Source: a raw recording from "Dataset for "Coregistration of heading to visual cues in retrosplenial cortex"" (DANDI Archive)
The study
The authors use two-photon calcium imaging in posterior dysgranular retrosplenial cortex of awake, head-fixed mice in a round, air-floated chamber with visual cues on its wall, asking how this cortex aligns the sense of heading with visual landmarks. The collection covers excitatory neurons and incoming axons, with heading changed by a motor, by the mouse's paws or by turning the mouse.

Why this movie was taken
Here the mouse (female SKKS127, Slc17a7-Cre; TITL-GCaMP6s) moves the chamber freely with its paws. The single grey panel shows GCaMP6s in excitatory neurons; brightening reports calcium rises from firing. Pixels are 1.63 µm (field about 780 µm). There are 150 frames, 0.4 s apart, 0 to 59.6 s, timed at 10 raw frames/s as in the paper (the file states about 20). Recorded heading changes mainly by about 9, 22.5, 33, 36-39 and 49.5 s and is otherwise nearly steady; floor speed is highest at 36-39 s (mean 36 mm/s). Cue positions are not recorded. This is an excerpt, cropped and reduced; 4 raw frames are averaged per frame after rigid sideways motion correction, with light smoothing and fixed contrast. Focus shifts remain, bleaching is uncorrected, and the view may be rotated or mirrored. The clip was not chosen for its content.

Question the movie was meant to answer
Does the activity of individual neurons vary with heading or chamber movement, and if so, which cells and when?

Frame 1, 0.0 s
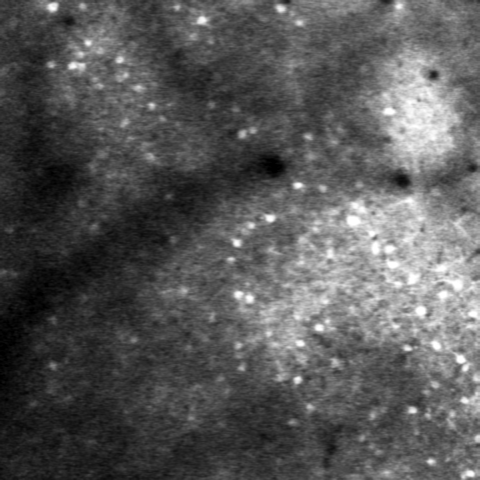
The tissue is a sheet of excitatory neurons in retrosplenial cortex, a region that other work shows combining head-direction signals with visual landmarks. When such a neuron fires, voltage-gated channels let calcium in, and GCaMP6s binds it and brightens. The sensor rises over a few hundred milliseconds and decays over a second or more, so each 0.4 s frame reports recent bursts, not single spikes.

Several dozen compact cell bodies, roughly 10-20 µm across, stand out above a finer haze of neuropil, the mixed dendrites and axons of many labelled cells. A few thin processes can be made out where the neuropil is brightest. Blood vessels carry no sensor: the round voids are probably vessels diving through the plane, and the broad dim band is probably the shadow of a vessel on the surface above. Neurons beneath it would look dim even when firing, so the uneven brightness is not a map of activity.

The bright cells may be firing now, or may simply hold more sensor or a higher resting calcium; one frame cannot separate these. The test is whether particular cells rise and fall as the mouse turns the chamber, either at certain headings or with paw movement itself, while their neighbours stay steady.

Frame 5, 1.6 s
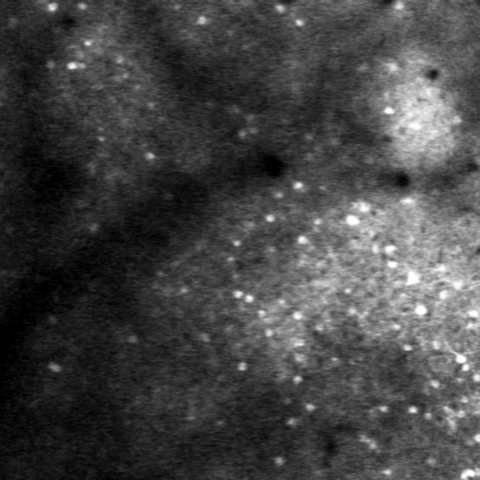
Neighbouring excitatory neurons are changing in opposite directions within about a second, as expected if separate subsets start and stop firing, although a small focus shift could add to this. Below the large vessel shadow, two cell bodies that were indistinct at first stand out by 0.8 s, and one of them is already fading slightly by 1.6 s. A nearby cell that started bright fades steadily over the same time, at a rate that fits GCaMP6s losing calcium after a burst. A pyramid-shaped neuron brightens and stays bright.

The neuropil haze also dims broadly, and many cells in the far patch across the shadow weaken. This could be less shared input to the local dendrites and axons, or the plane moving in depth. A process joined to one bright soma becomes clearer, which either calcium in that dendrite or a depth change could explain.

Recorded heading drifts by about 8° by 1.5 s while the floor moves slowly, so these changes accompany a small turn. One short episode cannot show tuning to heading or paw movement; repeats are needed.

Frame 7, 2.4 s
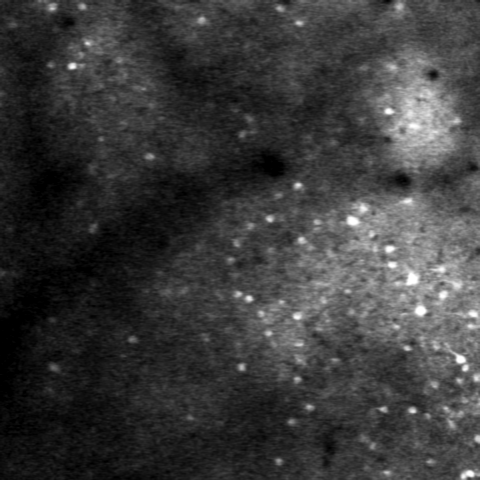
The local network seems to be quieting: the neuropil haze keeps dimming on both sides of the vessel shadow, step by step from 1.6 to 2.4 s, as if the mixed dendrites and axons were carrying less calcium. Several somata fade with it, including one beside a bright pair near the pyramid-shaped neuron, at a pace compatible with GCaMP6s decay after firing slows. The pyramid-shaped neuron and its large round neighbour stay bright, but both sit near the display's upper limit, so moderate calcium changes in them could go unseen. A small soma just below the bright cell with the process holds its contrast, against the general trend.

Depth movement remains a serious alternative. The largest sensor-free vessel void along the shadow looks broader by 2.4 s, which neuronal calcium alone would not readily explain, although dimmer tissue at its rim could also make it look wider. Recorded heading moved by about 8° before 1.5 s and is steady here, so the fading follows a small turn; one such sequence is not evidence of heading tuning.

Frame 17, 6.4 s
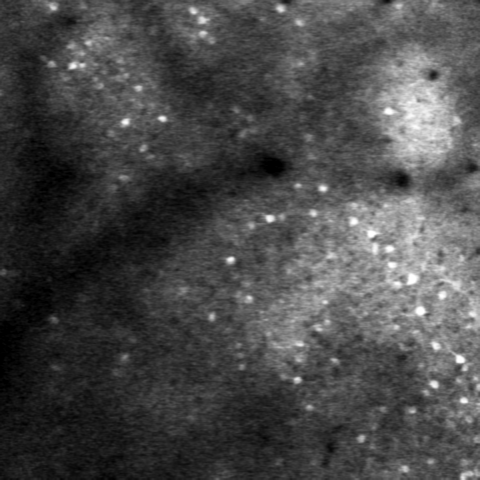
The set of bright neurons turns over within about two seconds, and most of the new set then persists, which fits either a change in which cells fire or a small depth shift. The neuropil stays dim until about 3.6 s, then recovers by 6.4 s, so the quieting noted earlier was brief.

Near the pyramid-shaped neuron, one soma brightens from 3.2 s while the large bright soma just above it fades. By 4.0 s another has appeared beside the pyramid-shaped cell, and several emerge across the vessel shadow. The small soma below the cell with the process, which had held against the trend, now fades.

So many swaps at once, far apart, with changed outlines around some small voids, suggest that depth movement contributes. A better calcium candidate comes later: a soma beyond the process-bearing cell, bordering the darker tissue, rises from faint at 4.8 s to a peak at 6.0 s after most of the swaps are over, as repeated firing loading GCaMP6s would do. Recorded heading is steady, so neither change shows heading tuning.

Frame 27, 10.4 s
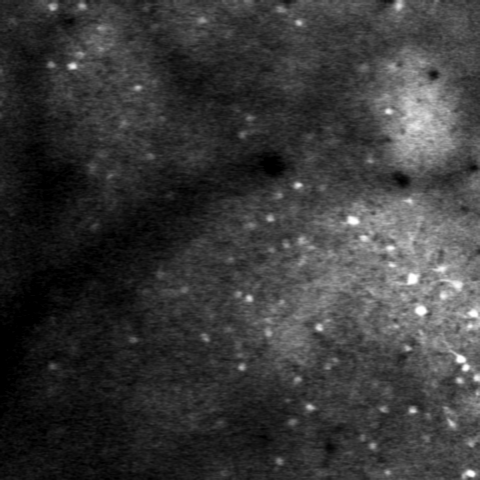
The set of visible neurons turns over again, this time with the turn itself: recorded heading moves by about 20° between 7.5 and 9 s while the floor moves. From 7.2 s a cell with a curved, probably dendritic, process beside the pyramid-shaped neuron emerges and stays bright. Scattered somata in the darker tissue strengthen by 8.0-8.8 s, and the process-bearing cell then shows more of its process while the small soma below it is bright again. This is much the same set as in the first two seconds, during the earlier small turn.

Turning or paw effort could recruit the same neurons each time, but depth movement probably accounts for most of it. Small sensor-free gaps away from the bright cells return to their earlier arrangement too, and adjacent somata trade places, such as a pair just below the shadow. In other work, running shifts the cortex by several micrometres, dimming some structures as others brighten [PMC7318612].

Many neurons across the shadow fade gradually by 10.4 s, and the soma that peaked at 6.0 s decays over about three seconds, which fits GCaMP6s. Two turns to different headings showing a similar set argue against a response specific to one heading.

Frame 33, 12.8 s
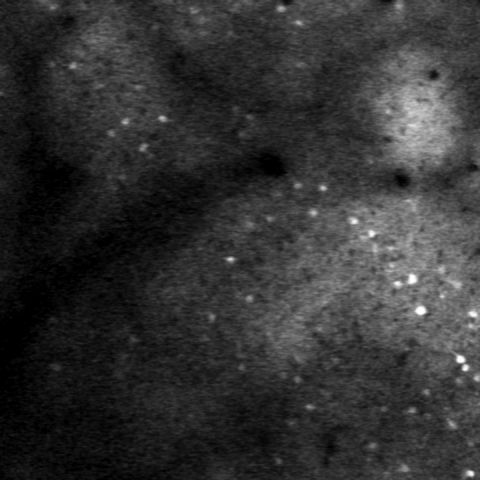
As the turn's effect wears off, a different set of excitatory neurons becomes visible over about a second, from 10.8 to 12.0 s, and settling of the brain in depth explains this better than a coordinated change in firing. A soma reappears beside the pyramid-shaped neuron, others appear just below the vessel shadow, and a small group appears across it. Most are still there at 12.8 s. This resembles the set described at 4.0-4.4 s, and sensor-free gaps go back with it, as if the plane had returned to that depth.

Other losses are slower: the cell with the curved process fades from about 10.8 s, and many somata and the neuropil keep dimming to 12.8 s. GCaMP6s decay after reduced firing could contribute. The longer-known process-bearing cell shows less of its process, yet the small soma below it stays bright, so the earlier state is not fully restored.

Recorded heading stays at its new value while the turn-linked cells disappear, so they do not report the heading now held. The pyramid-shaped neuron and its round neighbour look constant only because they are at the display's upper limit.

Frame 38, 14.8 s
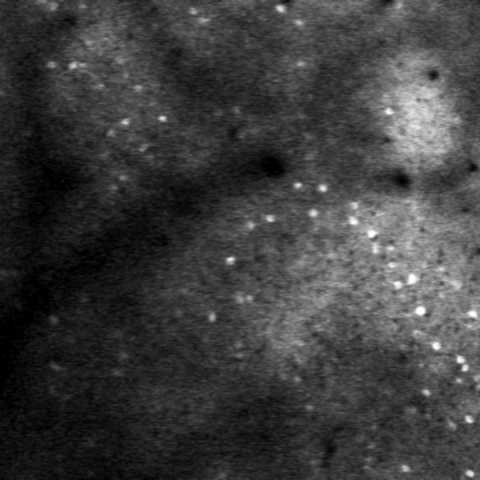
One neuron, lying between the large round cell and the process-bearing cell, gives a clear candidate for a calcium rise. It is barely visible at 13.2 s, half-way up at 13.6 s, bright by 14.0 s and still bright at 14.8 s, an onset and persistence that fit a burst with continued firing. But a curved, partly hollow profile appears beside it at the same time. GCaMP6s is usually kept out of the nucleus, so this could be a soma cut through its middle. The brighter cell had been visible up to about 8.0 s and faded by 9.6 s around the turn, so its return may also owe something to the plane still settling.

At 14.8 s several more somata stand out almost at once: below the vessel shadow, in the bright neuropil patch across it and near the field edge. More of them gain than lose, and the small sensor-free gaps hardly change, so a brief shared rise in firing is at least as likely here as depth movement. Recorded heading is nearly steady, so none of these gains can be tied to a turn.

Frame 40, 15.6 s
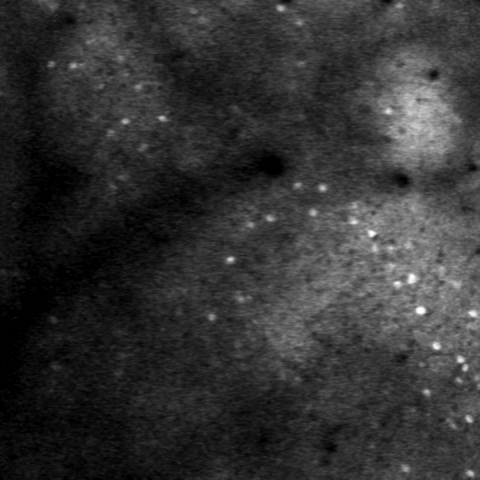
Many neurons that stood out at 14.8 s now weaken without a new set replacing them. The loss is already clear by 15.2 s in the row of somata below the vessel shadow, in cells across it and in the one at the edge of the bright neuropil patch, and most are still dim at 15.6 s. GCaMP6s decaying after a shared drop in firing fits this best. The loss runs one way, with roughly ten times as many somata losing contrast as gaining it, the neuropil dims with them, and the small sensor-free gaps keep much the same arrangement. A depth shift should instead exchange one set of cells for another, although a slight one cannot be excluded.

The candidate cell beside the large round neuron stays bright while the curved, partly hollow profile next to it almost disappears. Their separation weakens the earlier idea that depth alone brought both into view, although they could lie at slightly different depths. With heading nearly steady, the candidate's sustained signal cannot be tied to turning.

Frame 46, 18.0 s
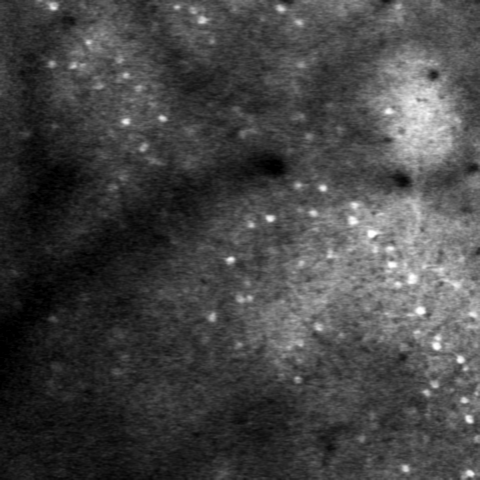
Two neurons give new candidate calcium rises. One just above the pyramid-shaped cell is faint at 16.0 s, brighter at 16.4 s and bright from 16.8 to 18.0 s, as repeated firing that loads GCaMP6s would do. The other touches the earlier candidate between the large round cell and the process-bearing cell: it goes from faint to bright between 16.4 and 16.8 s and is already declining by 18.0 s, the fast rise and slower fall expected of a burst. Their neighbours and the nearby sensor-free gaps change little, so slow drift is a weaker explanation for both.

Between 17.6 and 18.0 s the neuropil brightens on both sides of the vessel shadow in one step, many somata with it. Thin processes, probably dendrites, also clear: one runs toward the bright patch across the shadow, and the process-bearing cell shows a little of its process. The arrangement of gaps stays as it was, so a shared rise in input fits better than a new plane. The small soma below the process-bearing cell continues to fade. Heading is nearly steady, so none of these changes shows turning-related activity.

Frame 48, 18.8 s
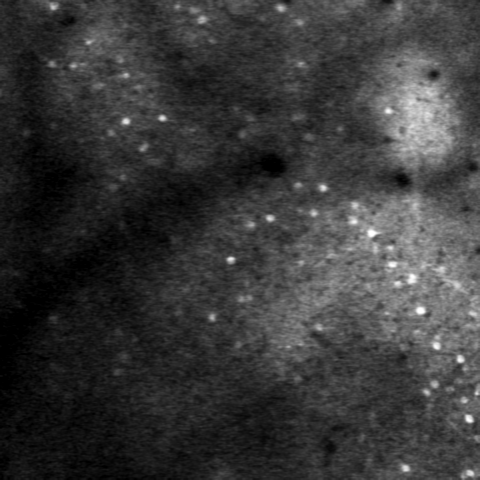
The broad gain seen at 18.0 s is already reversing, as if the shared input that raised it had passed. Most of the neuropil dimming occurs by 18.4 s, on both sides of the vessel shadow and in the bright patch alike, along with a small soma in the darker tissue. Two more somata follow by 18.8 s, one among the neurons below the shadow and one just above a bright cell nearer the field edge. The probable dendrite running toward the bright patch also loses its sharp outline.

The second of those somata is the one that had flashed at 16.8 s touching the earlier candidate. It is down to about half its peak by 18.8 s, a pace that fits GCaMP6s clearing calcium after a burst. Sensor-free gaps are arranged much as they were before the gain, so no return of the imaging plane is needed, though a slight one could hide beneath the dimming. Many bright somata, including one with a short tapering process, barely change. Heading is nearly steady, so these losses do not identify heading-tuned cells.

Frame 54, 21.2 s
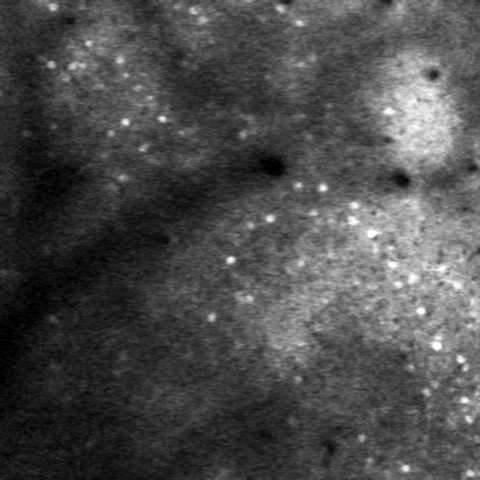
Two kinds of gain overlap here: one neuron brightens gradually enough to suggest a calcium rise, then a widespread change begins as the mouse starts to move. Near the field edge, a soma beside a bright, thin process (probably a dendrite) is faint at 20.0 s, clearer at 20.4 s and bright by 20.8 s. Repeated firing could load GCaMP6s at this pace, although drift could be exposing the soma. The curved-process cell, which was bright around the 9 s turn, returns beside it in one step at 21.2 s.

In that same step the neuropil brightens by about a fifth and the far patch across the vessel shadow regains many somata, as do neurons below the shadow. Some cells gain while others fade, and small sensor-free gaps start to rearrange, so depth movement is under way as well as any shared input. A soma by the darker tissue below the shadow had disappeared by 20.0 s.

Recorded heading is steady up to 21.0 s and has moved by about 14° at 22.5 s, so the step at 21.2 s may be the start of the turn, whereas the gain from 20.0 to 20.8 s precedes it.

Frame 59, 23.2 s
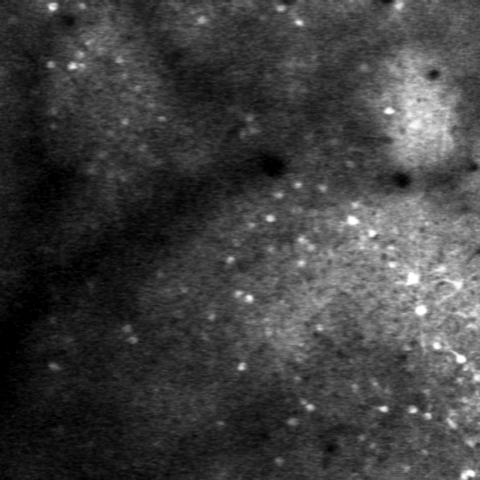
The visible neurons change again as the heading turns by about 14° between 21.0 and 22.5 s, and they are largely those seen around the 9 s turn. The row of somata in the darker tissue returns, faintly at 21.6 s and clearly by 22.0 s, and persists; one just below the vessel shadow also lights at 22.0 s, and the curved-process cell is bright. The same set at two different headings points to turning, paw movement or displacement, not to one preferred direction.

Movement of the brain in depth probably explains most of it. A sensor-free void at the edge of the shadow disappears by 22.0 s, and gaps elsewhere take up the arrangement they had at the earlier turn; calcium alone would not do that.

The pyramid-shaped neuron looked small and dim at 21.2 s, then becomes large and bright by 22.4 s, so steady resting signal alone no longer describes it. A burst could contribute, but its changing outline also fits a shifted plane. Neurons across the shadow fade more gradually, which may include GCaMP6s decay. Paw-driven turning could change firing and displace tissue together, so even a repeat is not proof of movement-related firing.

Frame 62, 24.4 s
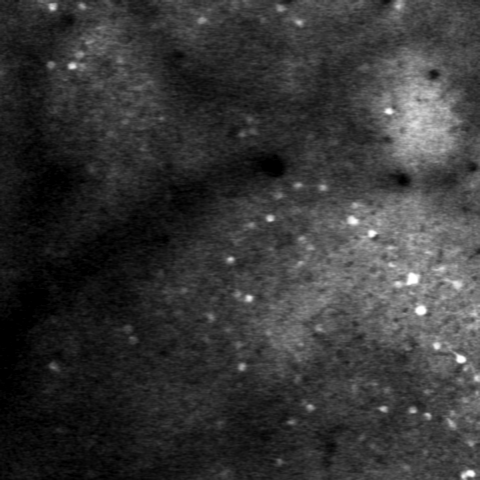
The neurons seen around the 22.5 s turn now fade, which fits GCaMP6s losing calcium as firing slows, probably together with the plane drifting back in depth. The scattered somata in the darker tissue, noted at 23.2 s, weaken progressively through 23.6 and 24.0 s, and the far patch across the vessel shadow and the general neuropil dim as well. The curved-process cell loses brightness and its fine, probably dendritic, branches by 23.6 s.

Against this trend, the soma touching the other side of the pyramid-shaped neuron returns: it is faint at 23.6 s, clear by 24.0 s and still present at 24.4 s. It is not a new cell. It appeared at about 4 s, was lost around the 9 s turn and came back by 12 s, so it again behaves as the reverse of the turn-linked set. A sensor-free void in the darker tissue lengthens at the same time, so depth movement is the likelier cause.

The recorded heading stays at its new value while the turn-linked cells fade, so they do not signal the direction now faced. Fading after a turn is compatible with movement-related firing, but displaced tissue settling back would look similar.

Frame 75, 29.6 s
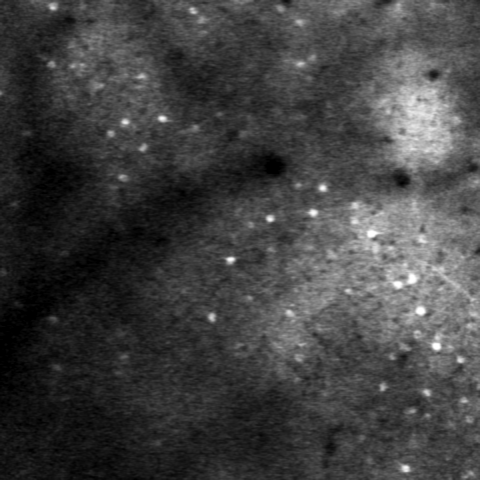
Some neurons appear to fall quiet slowly, then the visible population switches within about a second, which suggests calcium decay or slow settling followed by a depth shift. Below the vessel shadow, one of two neighbouring bright neurons fades steadily from 24.4 to about 28 s, while the other stays bright. That selective loss fits GCaMP6s decay as firing slows, but the same neuron faded at a similar pace after the 9 s turn, so gradual return of the plane after movement is an equal explanation.

Between 28.0 and 28.8 s, a pair at the field corner and a bright soma in the neuropil patch disappear, while other somata appear below the shadow. A group across it returns, having been faintly visible around 25-26 s. By 29.6 s a long, straight process, probably a dendrite, and a ring-like soma, probably cut through its sensor-poor nucleus, have become clear. Such scattered swaps favour a new plane over coordinated firing.

The soma touching the pyramid-shaped neuron, present for over 5 s, gains most after 28.0 s as that cell shrinks, another exchange that depth explains. Heading is nearly steady, so no turn explains the switch.

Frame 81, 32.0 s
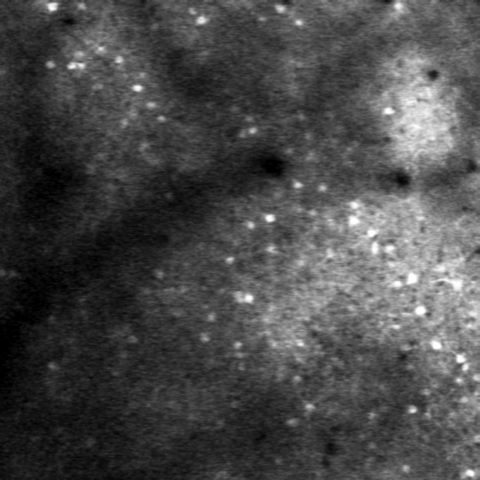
A shift in depth probably exchanges the visible neurons again, and a wider gain follows as the mouse begins to move. The long, straight process fades by about 30.4 s. Near 31.2 s a pair of somata below the vessel shadow, an elongated soma under another bright cell and a small soma near the field edge become clear. The soma touching the pyramid-shaped neuron weakens as that cell enlarges, reversing the exchange after 28 s and supporting a depth explanation for both. Across the shadow, one soma jumps from faint to bright between 29.6 and 30.4 s and stays bright, while the heading is still steady; sustained firing could do this.

The curved-process cell, faint from about 30.8 s, brightens sharply with its probable dendrite at 32.0 s, as it did around the 9 and 22.5 s turns. A burst loading GCaMP6s would fit, but neuropil and distant somata, including one in the bright patch, gain in the same step, so shared input or renewed displacement remains possible.

Recorded heading is unchanged at 31.5 s and has moved by about 22° at 33 s, with the floor moving, so the gain at 32.0 s falls within the turn's onset and cannot be called independent of it.

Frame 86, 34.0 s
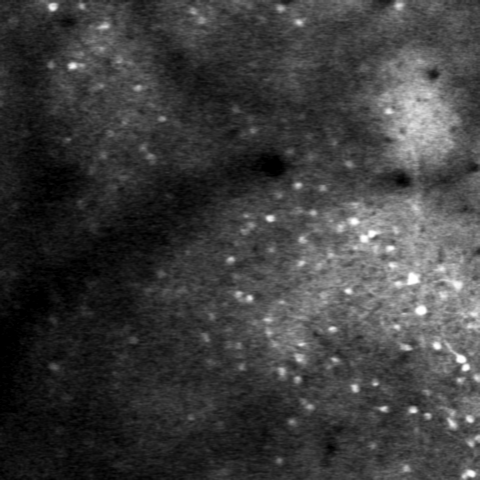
During the heading change by 33 s, the network shows the same gain as at the earlier turns, including those at 0-1.5, 9 and 22.5 s, so the coincidence is now a repeated pattern. Scattered somata in the darker tissue emerge from 32.4 s, fill in by 33.2 s and persist. A thin process, probably a dendrite, again sharpens beside a bright soma near the field edge. Each turn ended at a different heading, so the cells follow movement or displacement, not one direction. Neurons recruited by turning or paw movement could do this, but so could paw effort pushing the brain to the same depth, and the small sensor-free gaps also return to their earlier turn-linked arrangement.

One soma below the vessel shadow is barely visible at 32.8 s, bright by 33.6 s and stays so beside an already bright neighbour. It also lit at about 8.8 s, after the 9 s turn began, but not clearly at 22.5 s, so it is a partial movement candidate. The elongated soma nearby fades over the same time, and its neighbour dimmed when it last appeared, so depth could explain this swap too.

The neuropil and many neurons across the shadow dim by 34.0 s, which GCaMP6s decay may contribute to.

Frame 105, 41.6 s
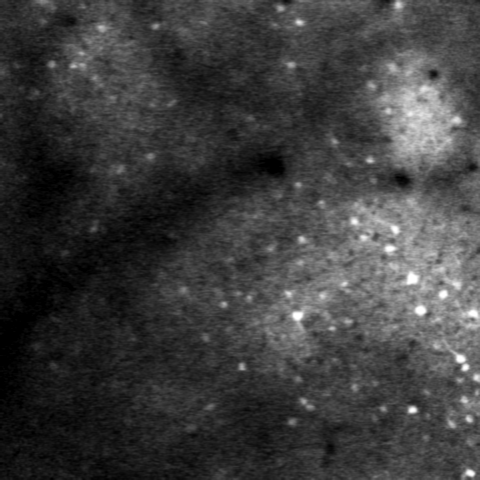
Through the largest turn, about 75° between 34.5 and 39 s with the fastest paw-driven movement at 36-39 s, the movement-linked set of neurons mostly stays in view instead of appearing and fading as before. Darker-tissue somata and neuropil dip at 36.4-37.2 s, then recover by 38-39 s, and the set gives way only after about 40-41 s. The neuropil is no brighter than at the smaller turns. One soma below the vessel shadow, lit at several earlier turns, steps up at 36.0-36.4 s, stays high through the movement and declines from about 40 s, so it follows movement more closely than most.

The arrangement of sensor-free gaps remains displaced over the same period, so continued paw effort holding the brain at another depth explains the persistence at least as well as firing.

Two other somata rise late. One beside the large round neuron grows from 38.8 to 40.4 s and stays bright. Another, toward the sparse tissue and last seen in the first seconds, is faint at 39.2 s and bright by 40.0 s, with a short process by 41.6 s. Bursts loading GCaMP6s would fit, particularly as surrounding neuropil dims, but new somata also appear in the patch across the shadow, so depth movement could expose these cells.

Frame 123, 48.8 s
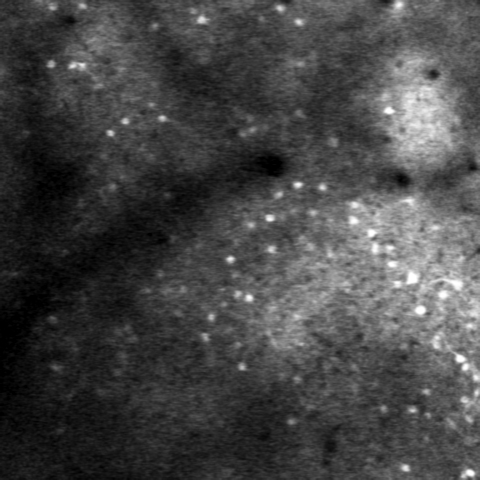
The neuron nearer the sparse tissue, noted from 40.0 s, appears to fall quiet: its soma and process dim steadily from 42.8 s and are nearly lost by about 47 s. Firing that tapers while GCaMP6s clears calcium would fit this pace.

The other gains are faster and scattered. Three somata across the vessel shadow and one below it appear by 42.8 s. A row beside the pyramid-shaped neuron, including the elongated soma, follows by 44.0 s, and both groups persist. The sensor-free gaps change with them, so the plane returning after the long movement probably explains much of this new set.

The curved-process cell lights from 43.2 s, dims by 47.6 s, then returns strongly with its process at 48.4 s. Recorded heading changes between 48 and 49.5 s, so this last rise belongs to the turn's onset, as at the 9, 22.5 and 33 s turns, making the cell a candidate for movement-related firing. However, heading was nearly steady at 43-45 s, and the longer-known process-bearing cell's process clears and fades with it, so paw effort or drift moving the plane could expose both.

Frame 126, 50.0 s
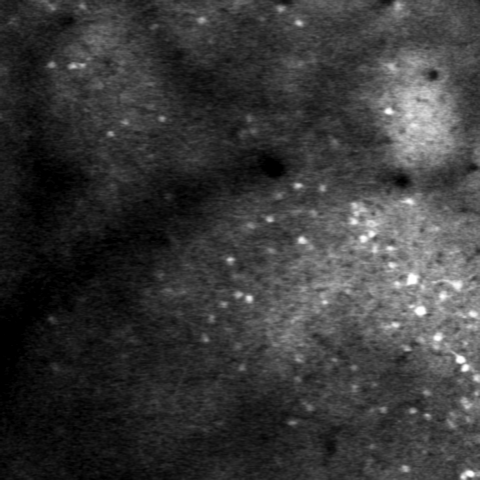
As heading changes between 48 and 49.5 s, the turn-linked set of neurons returns, but more weakly than before. Below the vessel shadow, the soma that stayed high through the fastest movement is indistinct at 48.4 s, visible at 48.8 s, at full brightness by 49.2-49.6 s and still bright at 50.0 s. At 49.2-49.6 s another soma joins a bright neighbour nearby, much as around the 9 and 33 s turns. Scattered somata emerge in the darker tissue, but only to about a quarter of their earlier rise, and they are already weakening by 50.0 s. The soma just above the process-bearing cell, faint since about 47 s, grows bright and compact.

Turning or paw movement could recruit these cells, but many gains within a second still fit the brain being pushed to a recurring depth. A ring-like soma, probably cut through its sensor-poor nucleus, appears in the same step, supporting displacement.

The far patch across the shadow and the neuropil dim by 50.0 s, which GCaMP6s decay may contribute to. The curved-process cell dims only as much as the neuropil around it and keeps its contrast, so it has not switched off with the turn.

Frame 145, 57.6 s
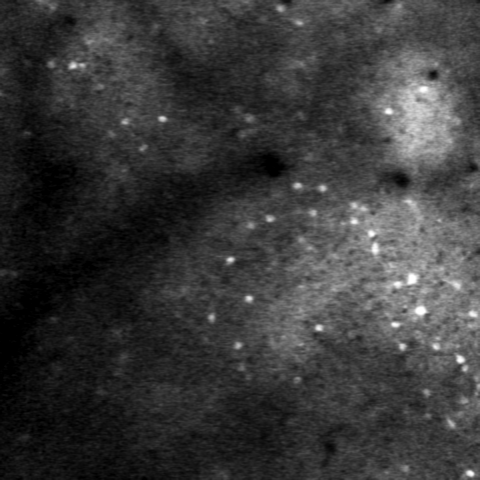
The neurons seen around the 49.5 s turn fade within a few seconds while the heading is held, so firing may be slowing as displaced tissue settles back. The soma below the vessel shadow that led that gain weakens by 51.2 s and is nearly lost by 53.2 s, a pace that fits GCaMP6s decay. It then lights again between 56.0 and 56.4 s and starts to fade by 57.2 s, with heading steady, so it is not active only during turns.

The elongated soma above the pyramid-shaped neuron brightens to 55.2 s and remains bright. It had been nearly as bright at 44-48 s and dipped through the turn, so this is mostly a recovery, which the returning plane could explain.

The sharper late gains are better calcium candidates. A soma bordering the darker tissue emerges at 54.8 s and strengthens to 56.8 s, and one in the bright patch appears at 55.2 s. Another below the large round neuron is clear by 56.4 s, and one nearer the darker tissue rises at 57.2-57.6 s. They come on at different times while most neighbours hold steady. Just above the process-bearing cell, one soma gives way to another immediately below it, so drift still contributes. None of these gains has a matching turn.

